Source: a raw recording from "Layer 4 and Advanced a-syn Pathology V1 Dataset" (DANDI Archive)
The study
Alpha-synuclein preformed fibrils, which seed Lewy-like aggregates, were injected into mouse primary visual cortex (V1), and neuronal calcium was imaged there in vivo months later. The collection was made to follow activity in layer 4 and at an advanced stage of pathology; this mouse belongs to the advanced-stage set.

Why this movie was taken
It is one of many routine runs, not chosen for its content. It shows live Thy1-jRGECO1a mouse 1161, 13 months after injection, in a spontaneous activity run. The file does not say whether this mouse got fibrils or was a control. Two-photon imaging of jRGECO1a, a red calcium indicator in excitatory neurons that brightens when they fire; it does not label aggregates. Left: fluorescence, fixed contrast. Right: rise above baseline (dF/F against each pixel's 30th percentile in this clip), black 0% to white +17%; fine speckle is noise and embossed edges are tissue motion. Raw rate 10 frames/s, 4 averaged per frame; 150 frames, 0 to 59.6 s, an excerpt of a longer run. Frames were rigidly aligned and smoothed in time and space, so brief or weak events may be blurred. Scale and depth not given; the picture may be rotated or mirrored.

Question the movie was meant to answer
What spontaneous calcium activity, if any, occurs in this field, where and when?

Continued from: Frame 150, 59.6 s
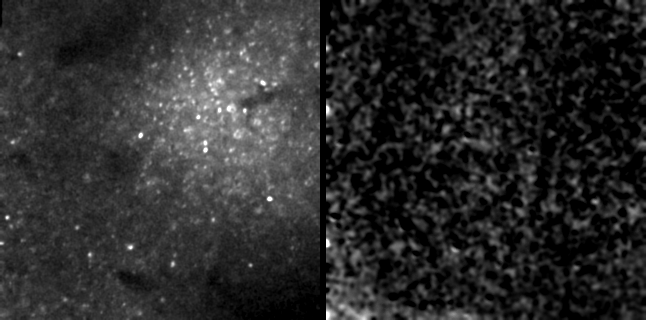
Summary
Excitatory neurons fill this V1 field with intermingled dendrites and axons. When they fire, calcium enters and jRGECO1a brightens, so shared synaptic drive appears as a diffuse neuropil glow and single-cell firing as a soma-shaped flash. Over the minute the tissue was mostly quiet, with intermittent diffuse rises and no convincing somatic transient. Waves came and went in the dim corner, the strongest about 7% at 3.6 s and 6% at 7.6 s. A field-wide rise peaked at 16.4 s at about 11%, and 15% in a mid-field band, and was over by 17.2 s. Another, along the dim side, peaked at 22.4 s at about 10% and ended by 23.2 s, with a weaker one at 24.0 s. The field was quietest near 26-27 s and again near 43-44 s; between these, rises returned at 34.0, 35.6-36.0 and 38.0 s. The tissue jolted at 48.8-49.6 s. Afterwards the field stayed 2-3% elevated, the dim side rose to 6-8% at 52.0-52.4 s, and both ended by 53.6 s. The extreme corner brightened at 59.6 s. Spots on steady puncta showed displacement rather than firing throughout.

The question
Partly answered. The best candidate activity is brief, diffuse neuropil signal at 16.4 s across most of the field and around 22.4 s along the dim side. The first lasted only a few tenths of a second; its apparent spread over 16.0-16.8 s comes from blending of neighbouring frames. The second lasted about a second. In both, the puncta kept their position and their brightness, to within about 2%, as the neuropil rose, so sideways motion and illumination change do not explain the rises and focal shift is unlikely, though not excluded. The fast falls are no objection: in Thy1-jRGECO1a mice the signal of V1 cells halves in 110-180 ms (PMC6181368). Other rises are weaker evidence: at 35.6-36.0 and 48.8 s the puncta blurred and dimmed, at 52.0 s they did so slightly, and 59.6 s hugs the margin. No individual neuron fires convincingly, although weak or brief firing could be hidden; other runs of this dataset, including this mouse at 11 months, do show clear cell-sized flashes. With treatment unknown, nothing here can be attributed to alpha-synuclein.

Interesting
1. Compact puncta stay bright throughout and show no convincing transients, even when the surrounding neuropil rises by 11%. They are most likely indicator held in lysosomes, as reported for jRGECO1a and in Thy1-jRGECO1a mice (PMC4846379, PMC6181368), with lipofuscin as an alternative in an ageing brain. I am fairly confident they are not firing somata. Test with emission spectra, unlabelled littermates, and LAMP1 and phospho-synuclein staining of the same tissue.

2. Neuropil appears to rise without visible somatic firing. The plane may hold few labelled somata, incoming axons may be active while local cells stay silent, or the signal may come partly from neuropil above or below the plane. Confidence in the rise at 16.4 s is moderate, in its source low. Test with a z-stack, faster imaging alongside a calcium-insensitive fluorophore, and axon-only or soma-targeted indicators.

3. Rises favour particular territories: tissue around the elongated vessel shadow rises only about half as much at 16.4 s, and the dim corner lights up repeatedly. This could reflect uneven drive, more out-of-focus light in some places, or focal tilt; for a burst this short, the 0.1 s needed to scan each raw frame could also shape the band. The pattern is moderately secure, its cause is not. Test by repeating at neighbouring depths with vessel labelling and recordings of running and pupil size.

